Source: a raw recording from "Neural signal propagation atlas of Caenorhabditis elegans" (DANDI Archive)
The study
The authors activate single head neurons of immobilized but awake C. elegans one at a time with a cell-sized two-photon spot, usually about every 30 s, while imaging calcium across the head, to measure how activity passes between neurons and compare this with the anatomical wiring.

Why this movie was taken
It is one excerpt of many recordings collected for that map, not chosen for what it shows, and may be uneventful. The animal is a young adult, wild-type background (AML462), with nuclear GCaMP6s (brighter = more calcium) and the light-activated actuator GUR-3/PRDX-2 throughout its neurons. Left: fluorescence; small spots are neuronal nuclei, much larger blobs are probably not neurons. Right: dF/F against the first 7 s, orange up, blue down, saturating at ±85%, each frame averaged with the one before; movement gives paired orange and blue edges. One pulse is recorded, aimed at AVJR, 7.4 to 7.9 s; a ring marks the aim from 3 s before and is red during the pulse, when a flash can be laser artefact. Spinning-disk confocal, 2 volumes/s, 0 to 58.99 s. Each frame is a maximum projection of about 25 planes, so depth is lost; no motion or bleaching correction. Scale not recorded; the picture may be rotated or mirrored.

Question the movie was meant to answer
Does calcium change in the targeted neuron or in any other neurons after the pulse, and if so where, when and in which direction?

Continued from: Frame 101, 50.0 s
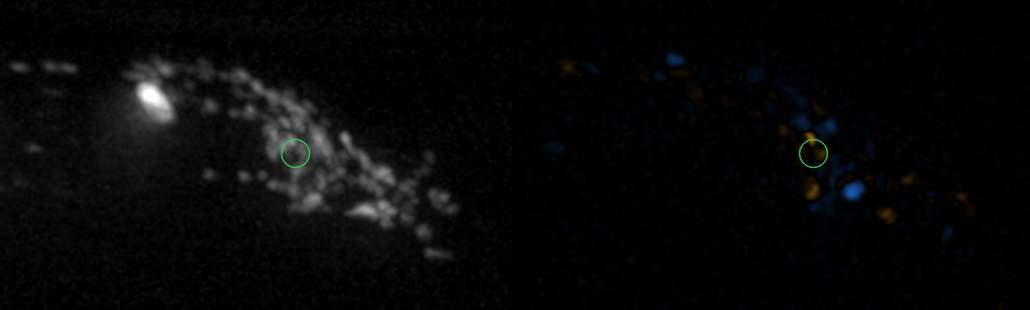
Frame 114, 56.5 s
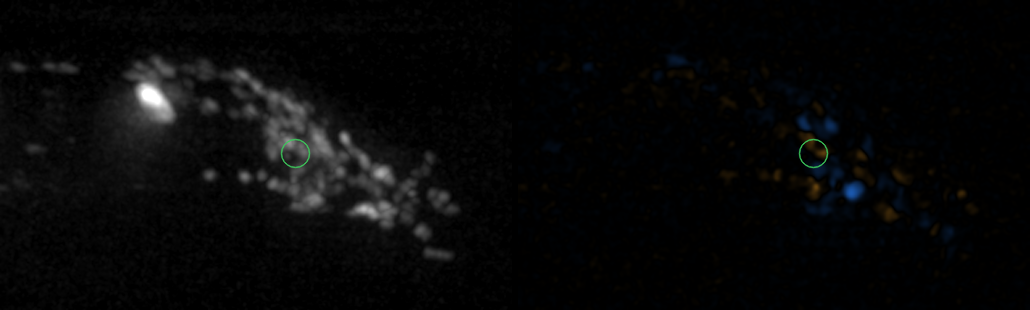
The second neuron has nearly recovered: its GCaMP6s signal fades gradually from 50.0 s to about a quarter above baseline by 56.5 s, nearly 50 s after the pulse. Pumps have probably cleared most of the calcium from its long active state. The two decreases next to it stay in place, about 30% and 50% below their starting levels, and probably mark other cells with less calcium rather than movement edges.

At the probable AVJR site, the signal flickers within about a second, stronger at 51.0, 53.0 and 55.5 to 56.0 s and weaker between, but averages nearly half above baseline. The third neuron stays weakly raised and stretches at 53.0 and 56.5 s, when paired increases and decreases spread through the ganglia, and the isolated nuclei behind the cluster also brighten at 56.5 s. Shared small tissue movements explain the flicker better than repeated firing, while the raised average suggests continuing calcium entry.

The compact decrease ahead of the third neuron remains strong and fixed, outlasting the activity around it. A lasting calcium fall fits best; inhibition by AVJR remains unproven, because the fall cannot be timed to the pulse. In the file near the large bright body, the decreased nucleus regains a little. The forward increase persists weakly.

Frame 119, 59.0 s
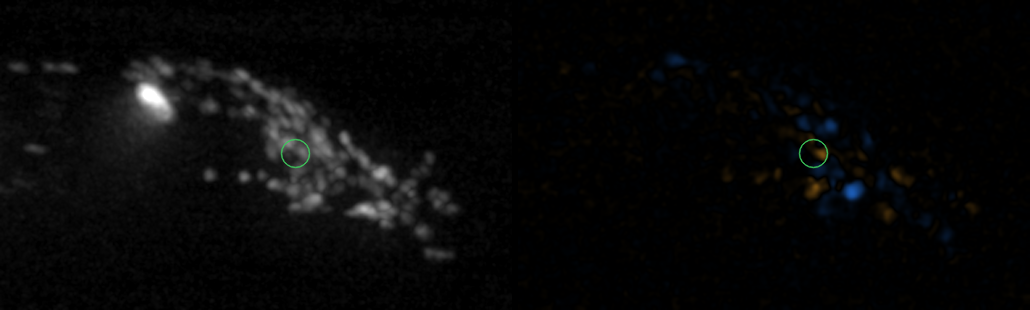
The network ends only partly recovered, with no new recruitment in these last 2.5 s. The second neuron's trace fades to about 20% above baseline, so its calcium is probably almost cleared. The third strengthens slightly around 58.0 to 58.5 s, then spreads out, and remains about half above baseline. The probable AVJR site flickers around the same level. These swings resemble earlier movement and do not establish new firing.

The compact decrease ahead of the third neuron stays near 80% below its start, most probably a lasting calcium fall in a cell that was bright at rest. The weaker decreases beside the second neuron also remain.

Over the whole movie, a neuron at the aim site, probably AVJR, rose about 3 s after pulse onset, neared baseline within 13 s, and rose again from about 27 s to stay raised to the end. Two neighbours began rising about 7 s after pulse onset, while the first was near its peak, and stayed active much longer. That order fits slow spread from AVJR, but with a single pulse, spontaneous activity or stray light remains possible; repeated trials would be needed to decide.

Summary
In the worm's head network, depolarized neurons admit calcium, which nuclear GCaMP6s reports with delay, while pumps and buffers clear it. Before the pulse (7.4 to 7.9 s), the network showed only weak flicker; during it, a one-volume flash at the aim was probably laser light. A nucleus at the aim site, probably AVJR, became clear at 10.5 s, doubled in brightness by 13.5 s and neared baseline by 20.5 s, but its site rose again from about 27 s and stayed about half above baseline to the end. A second nucleus, on the ring's rear margin, and a third, beside the ring, began rising at about 14.5 to 15 s, while the first was near its peak. The second doubled its brightness by about 26 s and declined steadily from about 34 s. The third peaked near 32.5 s, with dips near 24.5 and 37 s, and stayed raised. A nucleus ahead of the third, bright at rest, lost nearly 80% of its signal, most of it between about 18 and 38 s; weaker falls grew beside the second neuron and in the trailing file, where one nucleus also rose slowly. The order of the rises fits slow spread from AVJR, but spontaneous activity could explain parts of it, and small movements add flicker.

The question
Partly answered. Calcium rises at the aim site, probably in AVJR, from about 10.5 s, 3 s after pulse onset, and is highest at 13 to 16 s (15.5 s). Two neighbouring nuclei then rise (both visible at 17.5 s and strong at 25.5 and 40.5 s). The aim site rises again without a pulse (32.5, 46.5 and 59.0 s). One nucleus falls strongly (25.5, 40.5 and 59.0 s): the head hardly shifts sideways, nothing beside it brightens to match, and other bright nuclei keep most of their signal, so displacement or bleaching explains it poorly. The changes are convincing as local calcium changes; their cause is not. Slow changes of this size also occur at many nuclei in other recordings of this dataset, the large fall cannot be timed to the pulse, and one pulse with no cell identities beyond the target prevents attributing them to AVJR signalling.

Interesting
1. The second neuron stays above half of its plateau from about 19 to 45 s, and the aim site becomes active again without a pulse. This could reflect self-sustaining depolarization, recurrent input or peptide signalling. The persistence is fairly certain; the mechanism is a guess, and a cell overlapping AVJR could produce the second rise. Repeated pulses, with and without *unc-31* (needed for dense-core vesicle release), and depth-resolved traces could separate these.

2. A nucleus that was bright at rest loses nearly 80% of its signal and stays low while its neighbours rise and recover. It probably marks a tonically active neuron that lost calcium, perhaps through inhibition: AVJ is coupled by gap junctions to RIS, a GABAergic neuron presumed inhibitory [PMC11651592], although neither RIS nor the falling cell is identified here. Confidence is good for the fall and low for the cause. A calcium-insensitive nuclear marker and no-pulse controls would test it.

3. The third neuron dips near 24.5 and 37 s while the second shows no matching dip, rising through the first and declining smoothly through the other. This suggests separate inputs or intrinsic fluctuations. Confidence is moderate, because its shape also changes with apparent movement. Motion-corrected traces, cell identification and silencing the second neuron would show whether their activity is coupled.

